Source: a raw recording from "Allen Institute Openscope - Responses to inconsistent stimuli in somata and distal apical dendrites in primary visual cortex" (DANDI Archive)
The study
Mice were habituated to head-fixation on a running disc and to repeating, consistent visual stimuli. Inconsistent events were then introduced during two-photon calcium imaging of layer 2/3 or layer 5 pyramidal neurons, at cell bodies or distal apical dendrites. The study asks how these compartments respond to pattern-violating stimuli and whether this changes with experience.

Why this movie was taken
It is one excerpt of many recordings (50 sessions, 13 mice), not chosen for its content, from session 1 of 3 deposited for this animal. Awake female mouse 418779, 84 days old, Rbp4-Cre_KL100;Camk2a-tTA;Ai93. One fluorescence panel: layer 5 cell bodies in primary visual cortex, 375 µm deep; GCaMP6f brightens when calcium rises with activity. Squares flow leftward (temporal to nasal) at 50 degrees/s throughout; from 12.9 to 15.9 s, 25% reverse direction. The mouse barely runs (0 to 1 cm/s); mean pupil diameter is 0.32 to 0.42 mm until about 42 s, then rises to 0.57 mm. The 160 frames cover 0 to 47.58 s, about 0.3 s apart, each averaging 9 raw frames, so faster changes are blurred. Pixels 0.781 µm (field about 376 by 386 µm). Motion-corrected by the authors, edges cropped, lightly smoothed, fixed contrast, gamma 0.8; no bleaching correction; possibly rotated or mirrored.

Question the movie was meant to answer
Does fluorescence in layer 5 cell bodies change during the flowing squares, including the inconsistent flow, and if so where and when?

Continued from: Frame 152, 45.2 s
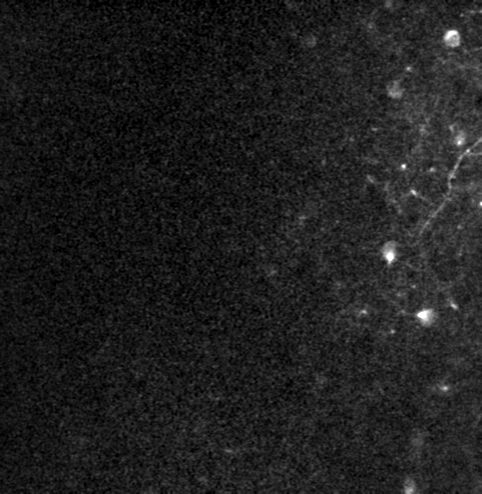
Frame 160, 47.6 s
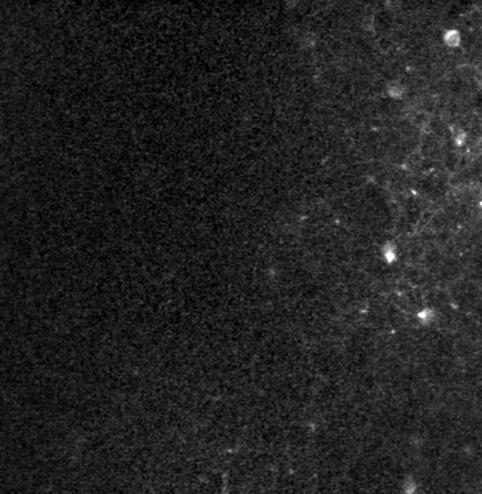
Layer 5 firing stays sparse to the end of the excerpt. The long dendrite lit at 45.2 s keeps its calcium at 45.5 s and fades over the next second, its lower stretch still visible at 46.1 s. This is slower than most thin branches here, suggesting a larger calcium load, a thicker process or further spikes.

At 46.4 s several cells probably fire nearly together. The neuron that burst at 5.7 and 41.9 s lights its node and the same branches once more, as do a process near the field edge and puncta beside the burst cell and at the lower edge of the darker region. Most branches are gone by 46.7 s, so these were brief invasions; shared input or chance could align them. At 47.0 s a different node beside an upper body flares with a short branch. The burst cell's soma keeps dimming toward baseline, its base still bright.

Overall, fluorescence changes in scattered somata and dendrites throughout regular flow, and the same few neurons fire repeatedly. The reversal brought only two brief rises in one upper soma and one flashing punctum, not a visible coordinated response. One excerpt cannot exclude weak or rare mismatch signals, or show that the widening pupil altered firing.

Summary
Layer 5 pyramidal neurons integrate thalamic, local and feedback inputs and send V1's output to other areas. Their spikes let calcium into the soma and can backpropagate into dendrites, where GCaMP6f reports recent firing. Here a limited set of neurons fired in sparse, brief bouts, and several lit the same tree again. One probable apical trunk and its branches filled at 5.7, 41.9 and 46.4 s; a trunk between two upper somata at 4.8, 20.0, 28.1 and 31.4 s; an arbor in the darker region at 4.5 and 37.1 s. One cell burst at 21.5 s and filled the same tree at 43.7 s, its thin branches recovering before its soma both times. A lower-edge soma and its dendrites filled at 35.9 s. Even the brightest body, which looked constant because its display saturates, filled radiating dendrites near 5 s and at 28.4 and 36.2 s. The field was quiet around the reversal (12.9 to 15.9 s). Bouts occurred with the pupil both small and widening, so a wide pupil was not required.

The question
The movie answers partly. Fluorescence clearly changes during consistent flow, in scattered somata and dendrites, most strikingly around 4.5 to 5.7, 20.0 to 21.5, 35.9 to 38.0 and 43.7 s. During the reversal the field was less active than in about 87% of 3 s stretches. One upper soma roughly doubled for a frame at 13.5 s and again at 15.0 s, and one punctum flashed at 15.3 s; most other main somata barely changed. That soma also fired under regular flow, at 0, 8.7 and 21.2 s, and in the next day's excerpt its largest rise came just before the reversal began. I therefore saw no coordinated mismatch response, and the soma's two rises cannot be told from its usual bouts. The large later bursts began more than 4 s after regular flow returned, so a direct link is unlikely. One reversal, few visible cells and near-saturated bodies leave weak or rare responses possible.

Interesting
First, in the cell that burst twice, the long straight neurite faded in step with the forked branches after 21.5 s but peaked a frame later than them at 43.7 s. Late spikes, local dendritic input or an axonal identity could explain this, with low confidence. Single-cell reconstruction with faster imaging of evoked spikes would test it.

Second, an intense spot persists at that cell's stem base and another in the brightest body, and both are present in the same field a day later, so they are lasting structures rather than sustained firing. I favour strongly labelled dendrite bases, moderately; indicator aggregates or autofluorescent lipofuscin are alternatives. Imaging at a calcium-insensitive wavelength, z-stacks and histology would separate them.

Third, bouts in different cells started together more often than expected when each cell's timing was shuffled, notably at 4.8, 20.0, 21.5 and 37.7 s. Shared input is the likeliest cause, though one neuron counted twice through separate branches or axial motion could contribute, so confidence is moderate. The epileptiform events known in some Ai93 lines are an unlikely cause: they were absent in 11 Rbp4-Cre;Camk2a-tTA;Ai93 mice without germline recombination [PMC5604087], and nothing here swept the whole field. Whole-session shuffles with field-potential recording and axial motion tracking would test it.

